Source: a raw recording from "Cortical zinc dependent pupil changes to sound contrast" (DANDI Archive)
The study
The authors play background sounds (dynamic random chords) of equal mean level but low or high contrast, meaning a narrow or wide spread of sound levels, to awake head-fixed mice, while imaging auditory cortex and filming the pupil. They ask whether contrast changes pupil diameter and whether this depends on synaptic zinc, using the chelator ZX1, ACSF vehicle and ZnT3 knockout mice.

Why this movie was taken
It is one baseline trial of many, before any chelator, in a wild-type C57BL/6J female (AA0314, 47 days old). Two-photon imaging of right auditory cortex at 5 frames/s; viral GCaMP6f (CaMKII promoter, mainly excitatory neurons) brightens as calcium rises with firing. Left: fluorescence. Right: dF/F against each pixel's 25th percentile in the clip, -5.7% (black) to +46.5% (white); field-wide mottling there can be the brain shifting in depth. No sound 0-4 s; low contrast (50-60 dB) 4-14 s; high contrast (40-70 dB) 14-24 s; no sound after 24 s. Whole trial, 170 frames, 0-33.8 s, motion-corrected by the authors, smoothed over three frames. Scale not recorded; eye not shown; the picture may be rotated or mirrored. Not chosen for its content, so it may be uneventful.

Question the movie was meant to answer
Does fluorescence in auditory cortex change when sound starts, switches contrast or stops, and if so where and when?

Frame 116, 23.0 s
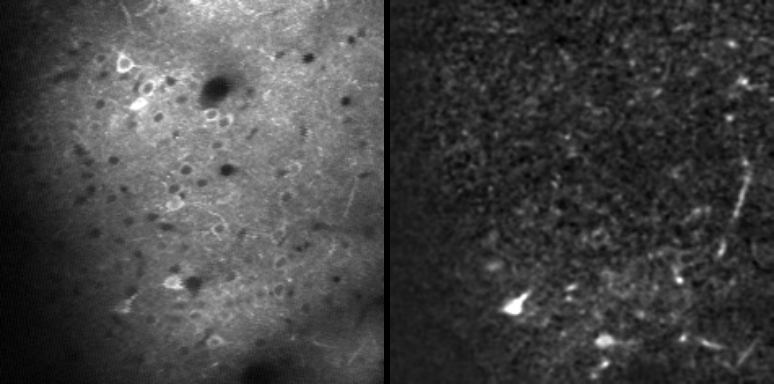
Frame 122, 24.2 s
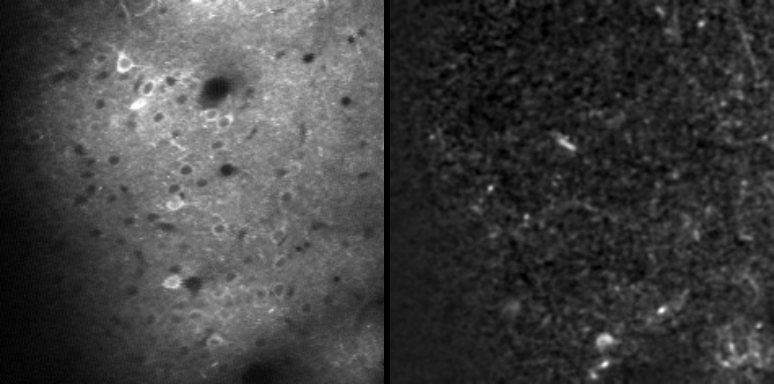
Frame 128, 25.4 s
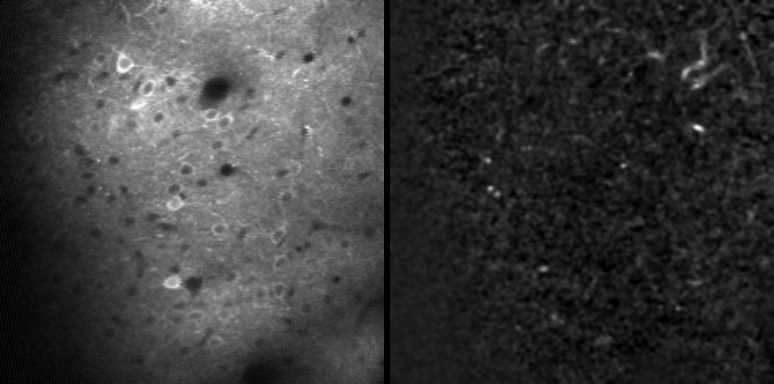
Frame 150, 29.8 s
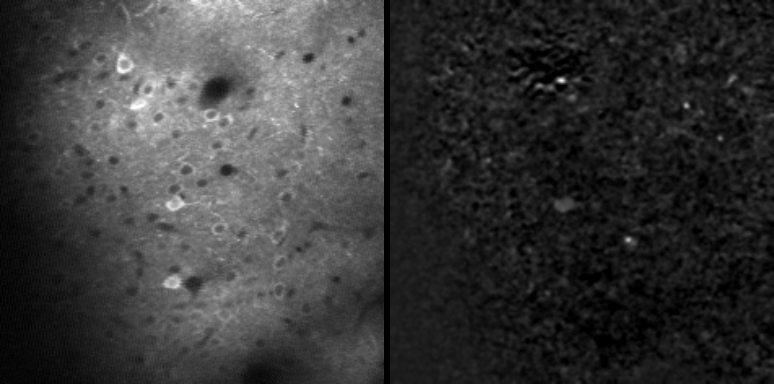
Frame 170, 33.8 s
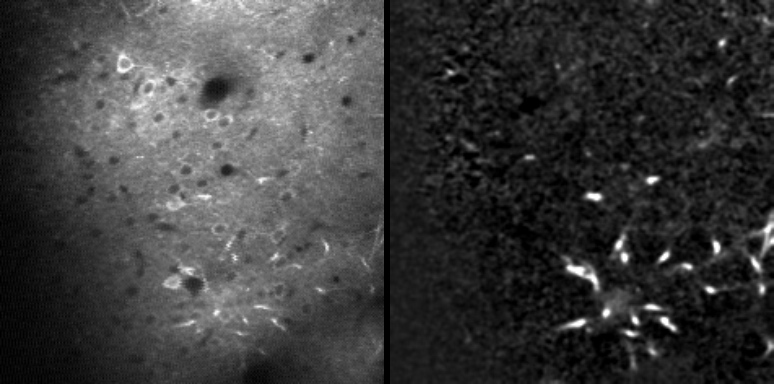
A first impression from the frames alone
One probable out-of-plane neuron lights a broken ring of dendrite segments twice in late silence, the second time more strongly. Frames: separate elongated segments around a weak haze light together at 30.8 s, are gone at 31.8-32.8 s, and nearly all return at the same places at 33.8 s, when the recording ends. Other bright cells and dark cell bodies hold their outlines. Knowledge: dendrites spreading obliquely from a soma above or below the plane would cross it as short pieces around the soma's blurred light. Inference: the segments are one neuron's arbor firing two bursts, giving dendritic signals far above the trial's neuropil responses, without sound. The difference in size could reflect spike number, or a global dendritic event added to somatic spikes. Three isolated segments farther up the field also light both times, so the arbor may be wide or a second cell may be coupled to it.

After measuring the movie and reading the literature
One hidden neuron's branches flash twice in silence
About 7 and 10 seconds after the sound stopped, the same twelve short nerve-fibre pieces around a faint glow lit up together, most likely branches of one nerve cell lying just outside the imaged plane and firing two bursts, which is normal behaviour for cortical cells.

Not testable here: tracing, a second trial of this mouse, and any recording of spikes. That the ring is one cell is therefore an inference, and what drove it is unknown.

A pyramidal neuron's dendrites spread in three dimensions. If the soma lies out of plane, the plane cuts its branches into short pieces around the soma's blurred light. A burst that invades those branches should light the pieces together.

That is what is seen. Twelve of twelve ring segments start in raw frame 154, peak at 30.8 s and halve in about 0.33 s. All twelve start again in raw frame 169 and are still rising when the trial ends. The two maps agree at r = 0.81, against 0.08 at most for shifted positions, and the pattern is absent from every earlier frame. A faint haze brightens at the centre in both bursts; none of 400 random discs rises as much. The segments exceed the sound-evoked neuropil two- to threefold while the tissue between them does not change. Registration is steady at the first peak, and smoothing cannot explain a repeated map.

The first reader's event is therefore real, and one neuron is the best reading of the ring (about 87%). Several measurements limit that claim. The second burst is wider as well as larger: of twelve segments outside the ring, all light in it and eight had missed the first, and the five upper ones start before the ring. At least some of these probably belong to other cells. One ring segment's region also lit once without the ring. A row gradient in burst 1 is only partly accounted for by line scanning. The second burst is cut off, so its size is a lower bound, and spikes alone cannot be told from an added dendritic event. The widening pupil suggests arousal or movement, untested.

Four similar arbors appear in three of five other mice, chosen by eye. Two, in other4 and other3, rise within one frame; one in other5 is less synchronous. Such events are ordinary in these data.

The record does not report this, and the paper could not be found. The nearest known result is PMC6974354: branches of one neuron correlate at 0.92, even in darkness. PMC6821494 and PMC9233502 show the same principle in L2/3, the latter in auditory cortex, and PMC12121936 groups scattered pieces by correlation. Only this instance is new.

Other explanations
1. Several neurons' neurites mingled in the ring and firing together: about 9%. Test needed: z-stack or more trials; cannot be run. For: population co-activity did occur in burst 2. Against: shared onset frame 12 of 12 twice, common centre and haze.

2. Depth shift or motion: under 2%. For: slight movement in frames 149-153 and at 170, where static correlation falls to 0.94-0.95. Against: shifts 0.15 px or less, stable registration at the first peak, transient-like decay, and larger decorrelation at sound onset (0.88) without the map.

3. Astrocyte: about 2%. For: star shape. Against: peak-to-half 0.33 s and separate thin segments; astrocyte events usually last seconds and the promoter is mainly neuronal (established knowledge).

4. Dendritic calcium spike added to somatic spikes, versus backpropagating spikes alone: cannot tell. The test needs a soma in plane and faster imaging. Ring ratios of 1.1-1.5 give no clear sign of one boosted branch, but burst 2 is unfinished.

5. Sound-offset response: unlikely, not excluded. Delays are 6.6 and about 9.6 s and the cell was silent at all earlier transitions.

6. Outlying segments belong to the same wide arbor: about 25%. For: the right-edge group starts burst 2 in the ring's frame (7 of 7). Against: mostly silent in burst 1.

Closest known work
Nearest: PMC6974354 (Francioni 2019, passages opened). L5 tuft branches of one neuron in awake V1 correlate at r = 0.92 (a branch of another neuron 0.13), also in darkness; branch-specific events are rare. Same: sibling pieces light together without a stimulus. Differs: L5 tuft, V1, reconstructed, 120 Hz.

PMC6821494 (Kerlin 2019, passages opened): awake motor cortex; most dendritic transients coincide with global events and almost none are independent in L2/3. Differs: traced, soma imaged, task.

PMC9233502 (2022, passages opened): auditory cortex L2/3; tuft branches of one neuron typically act alike, with occasional local events. Differs: anaesthetised, sound-evoked, traced.

PMC12121936 (2025, passages opened): one neuron can appear as disconnected, far-apart regions, grouped by correlation. Differs: hippocampal axons.

PMC13326863 (auditory cortex, spontaneous movement and pupil; abstract only): possible context.

Left as new: only this instance, in awake auditory cortex after background sound. No new principle.

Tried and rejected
Depth or motion artefact. Duplicate frames and saturation, at most 16 pixels per frame.

Could processing have produced it?
- Projection: none; this is a single plane, and the broken ring is itself a sectioning effect.
- Temporal smoothing: it spreads each onset by one frame but cannot create the repeated map; undoing it leaves a common onset frame. How the last frame was padded is not recorded, so frame 170's value is the least certain.
- Baseline or display: remeasured from the fluorescence panel after undoing gamma.
- Excerpting: the clip is the whole trial, but its end cuts burst 2, so peak, duration and decay are unknown.
- Selection: segments were picked from the bursts themselves, so amplitudes are biased up; the shifted-map and earlier-frame controls are not affected in the same way.

Earlier ring activation: none. Propagation down the field: not supported. A second arbor centre at right: no clear haze, field edge cuts it off. An automatic object count was unspecific, so other-mouse cases were chosen by eye. A first measurement there was poor (other4: 3 pieces, r 0.19, centred on the wrong cell) and was repeated on the arbor seen (13 pieces, r 0.58).

